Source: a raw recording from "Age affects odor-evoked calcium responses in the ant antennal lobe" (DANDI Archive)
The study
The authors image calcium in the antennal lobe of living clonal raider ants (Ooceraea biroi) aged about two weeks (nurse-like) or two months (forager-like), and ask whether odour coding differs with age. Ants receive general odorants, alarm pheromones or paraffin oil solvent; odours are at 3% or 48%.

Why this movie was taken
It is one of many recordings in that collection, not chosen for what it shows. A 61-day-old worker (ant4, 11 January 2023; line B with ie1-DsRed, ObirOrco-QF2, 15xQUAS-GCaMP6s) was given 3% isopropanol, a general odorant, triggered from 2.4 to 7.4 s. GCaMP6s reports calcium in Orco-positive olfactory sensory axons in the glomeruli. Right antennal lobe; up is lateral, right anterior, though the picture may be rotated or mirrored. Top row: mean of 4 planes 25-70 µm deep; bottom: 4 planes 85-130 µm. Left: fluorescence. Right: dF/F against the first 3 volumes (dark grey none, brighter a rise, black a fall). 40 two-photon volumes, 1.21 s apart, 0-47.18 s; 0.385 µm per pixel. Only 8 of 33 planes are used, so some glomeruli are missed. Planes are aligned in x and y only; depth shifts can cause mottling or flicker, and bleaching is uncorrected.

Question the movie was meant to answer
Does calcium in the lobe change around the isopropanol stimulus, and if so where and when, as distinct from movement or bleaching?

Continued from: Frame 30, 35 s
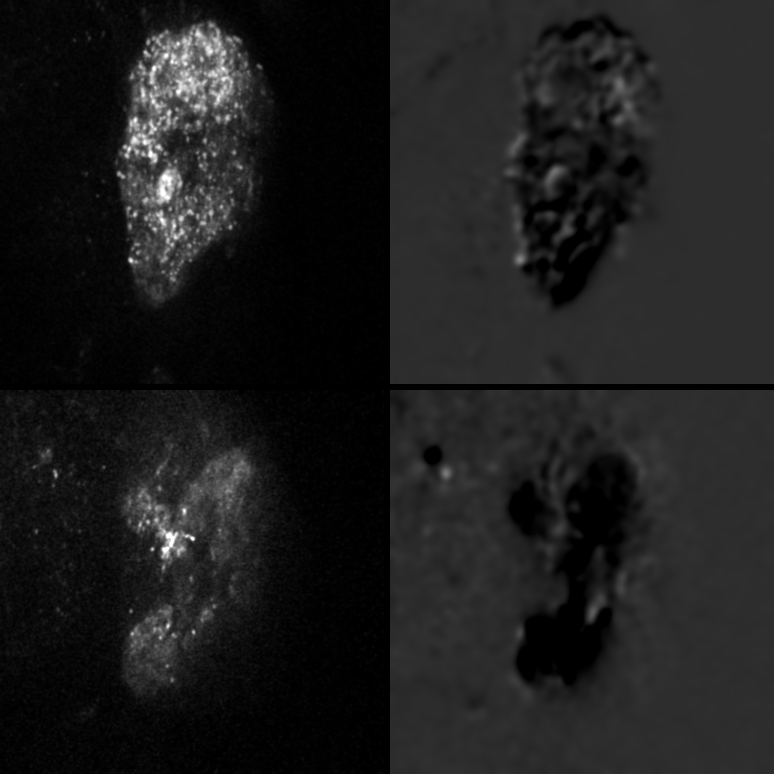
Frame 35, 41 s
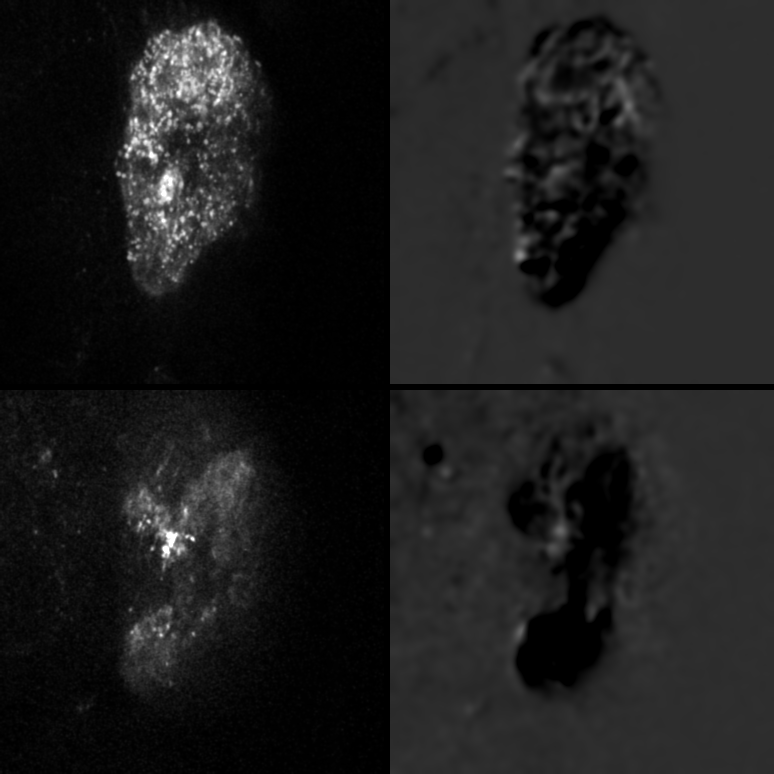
The sensory axons still show no change that can be tied to isopropanol, about 34 s after the odour ended; the lobe is probably moving back and forth between similar depths. The medial cluster's fall filled in at 36 s, regained small gaps and a raised anterolateral strand at 40 s, then filled in again at 41 s. The superficial neuropil darkened anteromedially at 36 s, partly recovered, and darkened again at 41 s with its medial tip drawn in. Such a shared, repeated course suggests recurring body movement, perhaps muscle activity or haemolymph pumping, though volumes 1.2 s apart cannot define a rhythm.

The bright varicosities where the lateral clusters meet rose by 38 s and stayed raised, breaking into compact spots at 41 s. Because the rise outlasted these shifts, spontaneous calcium entry is possible, but it began as the neighbouring posterior lateral cluster briefly brightened, so refocusing remains likely. The superficial terminal cluster stays sharp while its slight rise has become indistinct, giving no support for sustained calcium entry.

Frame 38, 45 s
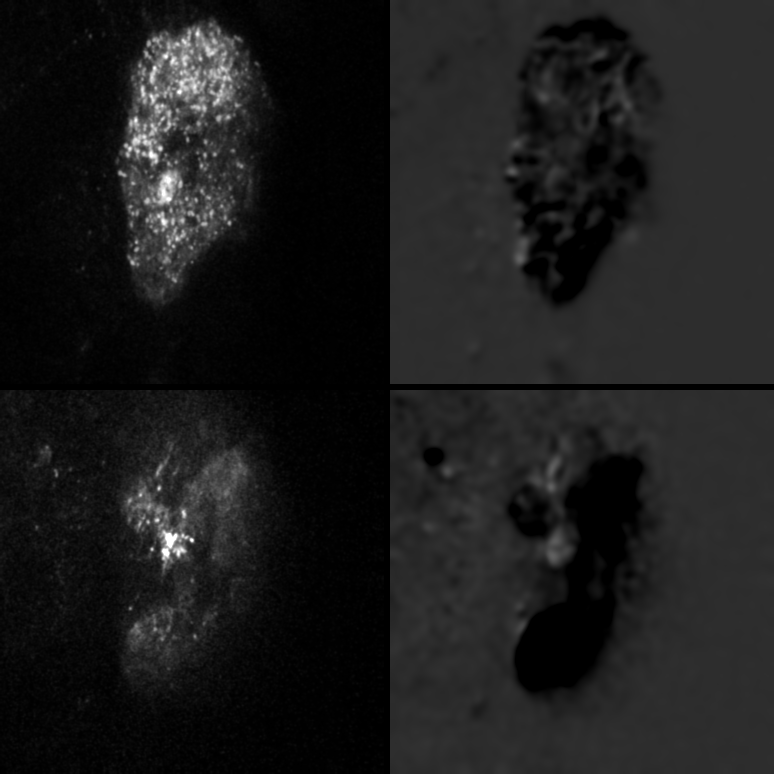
The sensory axons still show no change that can be tied to isopropanol, about 37 s after the odour ended; the lobe has probably shifted depth again. The bright varicosities where the lateral clusters meet dimmed slightly by 42 s, then rose as a broader, rounded patch at 44-45 s, though only about 15% above baseline. Spontaneous calcium entry into these terminals remains possible. However, the axon strands just lateral to them also sharpened and rose by 45 s, while the anterior lateral cluster's fall became more uniform, which together favour refocusing.

The medial cluster dimmed to less than half its baseline and lost distinct varicosities, and its fall closed over the anterolateral gap that had persisted through 44 s. Bleaching may deepen this loss, but the abrupt closure fits displacement better. In the superficial lobe, the anteromedial fall broke into stripes at 44 s, then closed again at 45 s as the lateral border darkened further. The deep and superficial neuropil thus reached their dimmest levels so far in the same volume. A shift in depth would do that more readily than inhibition of one group of axons.

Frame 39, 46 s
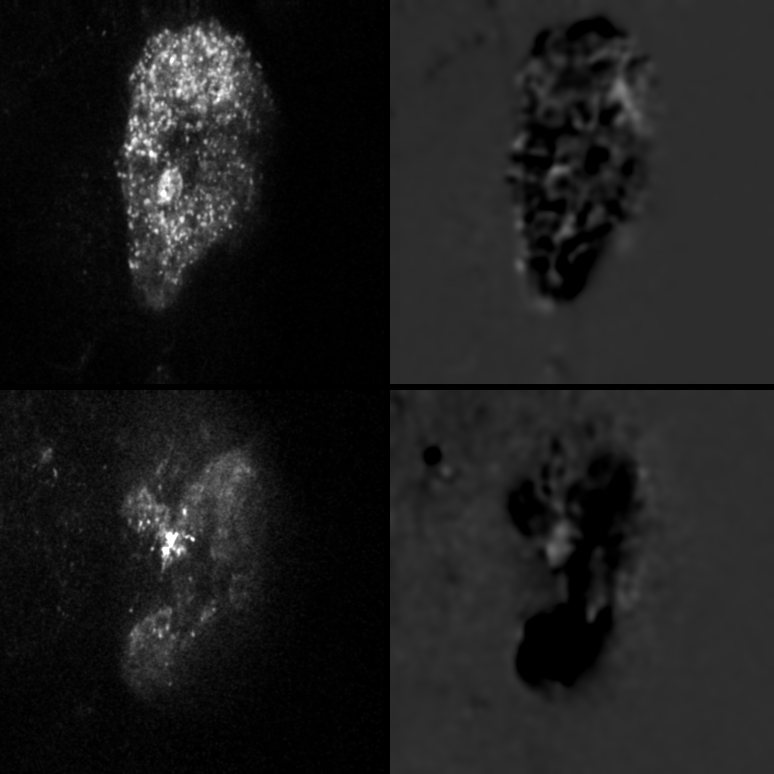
The sensory axons still show no change that can be tied to isopropanol, about 39 s after the odour ended; the lobe has probably shifted depth again and stretched slightly medially. The axon strands between the lateral clusters lost their sharp outline and went from a rise to a patchy fall, while the anterior lateral cluster's fall broke up at its lateral end. The anterolateral gap beside the medial cluster reopened around a raised strand. In the superficial lobe, the medial tip reached further, a thin process outside it came into view, and the anterolateral axons rose as they did at 29 s.

The bright varicosities where the lateral clusters meet stayed raised although the strands reversed, so the shared rise at 45 s is weaker evidence for refocusing than I suggested. Spontaneous calcium entry there remains possible, but it began far too late to be a direct odour response. A weak response at 2.4-7.4 s could still be hidden by movement this large.

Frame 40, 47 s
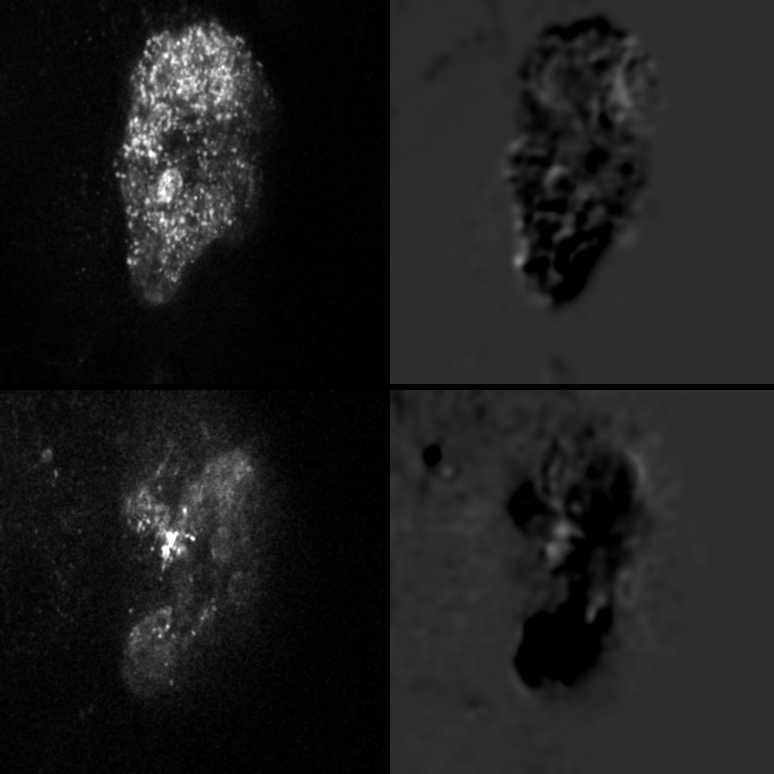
The recording ends with the sensory axons of the lobe showing no change that can be tied to isopropanol, about 40 s after the odour ended; the lobe has probably slipped partly back from its 46 s position. In the superficial neuropil, the medial tip drew in, the thin process outside it faded and the anterolateral rise weakened, while mottling softened in the lateral half. In the deep planes, the anterior lateral cluster's fall broke up further and a small rounded profile, perhaps a glomerulus, appeared at its medial end. The medial cluster's fall remained.

The varicosities where the lateral clusters meet are still raised but have split into compact spots, as at 41 s. Late spontaneous calcium entry there remains possible, though refocusing could produce the same pattern.

Overall, no rise inside the lobe stayed in place during the odour and then decayed. The branched fibre posterior to the lobe did follow that course, peaking at 8 s, and it never lit up again. For the lobe itself, the result does not show that these axons ignore 3% isopropanol: movement could hide a weak response, and unsampled glomeruli could have responded.

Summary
Orco-positive sensory axons bring odour information from the antenna into antennal lobe glomeruli, where they synapse onto projection neurons and local interneurons. GCaMP6s reports calcium in these axons, so a response should brighten particular terminals in place during the odour, then decay. No such sequence appeared inside the lobe. It did appear in a branched, beaded fibre posterior to the lobe: this brightened from 5-7 s, stood at more than twice its resting level at 8 s and was back to rest by 16 s. The lobe was shifting even during the baseline volumes (0-2 s), with paired rises and falls at its edges. During isopropanol (2.4-7.4 s) the medial deep cluster dimmed and strands between the lateral clusters rose. The superficial anteromedial border darkened most just afterwards, at 8 s. The lobe partly returned at 11 s, moved again by 17 s, and shifted abruptly at 25 and 29 s. The medial cluster's fall broke up at 25 s, closed by 29 s and persisted to 47 s.

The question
The movie answers only partly. Within the lobe I saw no calcium change attributable to isopropanol. The strand rise at 6 s was already present at 2 s and recurred at 19-21 s without odour, while a small superficial rise at 5 s had gone by 6 s. Displacement probably dominates there, because distant structures changed together at 25 and 29 s. Bleaching may deepen the medial cluster's lasting fall, but cannot explain its partial reversal at 25 s. Brief inhibition is unlikely, though not excluded. Outside the lobe, the branched fibre is the one change that followed the odour: it began rising before the large superficial shift at 8 s, outlasted the partial return at 11 s, and stayed dim through the bigger shift at 25 s. Calcium is therefore its likely cause, but one trial without a solvent control cannot show that the odour itself drove it. A weak response in the lobe could be hidden by movement, and unsampled glomeruli could have responded.

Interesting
1. The branched fibre may carry an odour-linked signal outside the lobe. In another isopropanol recording of this ant, a matching branch rose during the odour with the lobe steadier, and similar processes rose in a second ant; in a third ant the change was small. With ethylpyrazine in this ant, fibres beside the lobe rose from about 6 s and again near 25 s, so they are probably neither specific to isopropanol nor strictly tied to odour. I am fairly confident of the calcium rise, but not of its cause. The fibre could belong to a sensory axon or another labelled neuron, driven by odour, airflow or the ant's own movement. Tracing it in a full stack, with solvent-only trials, would separate these.

2. Varicosities where the lateral clusters meet rose from 38 s and were still raised at 47 s, but only 10-15% above baseline at most, and they had risen almost as far at 25-28 s when the lobe shifted. Refocusing is at least as likely as spontaneous activity. A calcium-insensitive marker in the same axons and full-depth registration would tell.

3. The lobe seemed to revisit similar depths, notably at 35-41 s, bringing a ring-like profile anterior to the medial cluster in and out of focus. Muscle activity or haemolymph pumping might move the brain. Movement is likely; its source is a guess. Faster single-plane imaging with simultaneous video of the body could test whether the two are coupled.

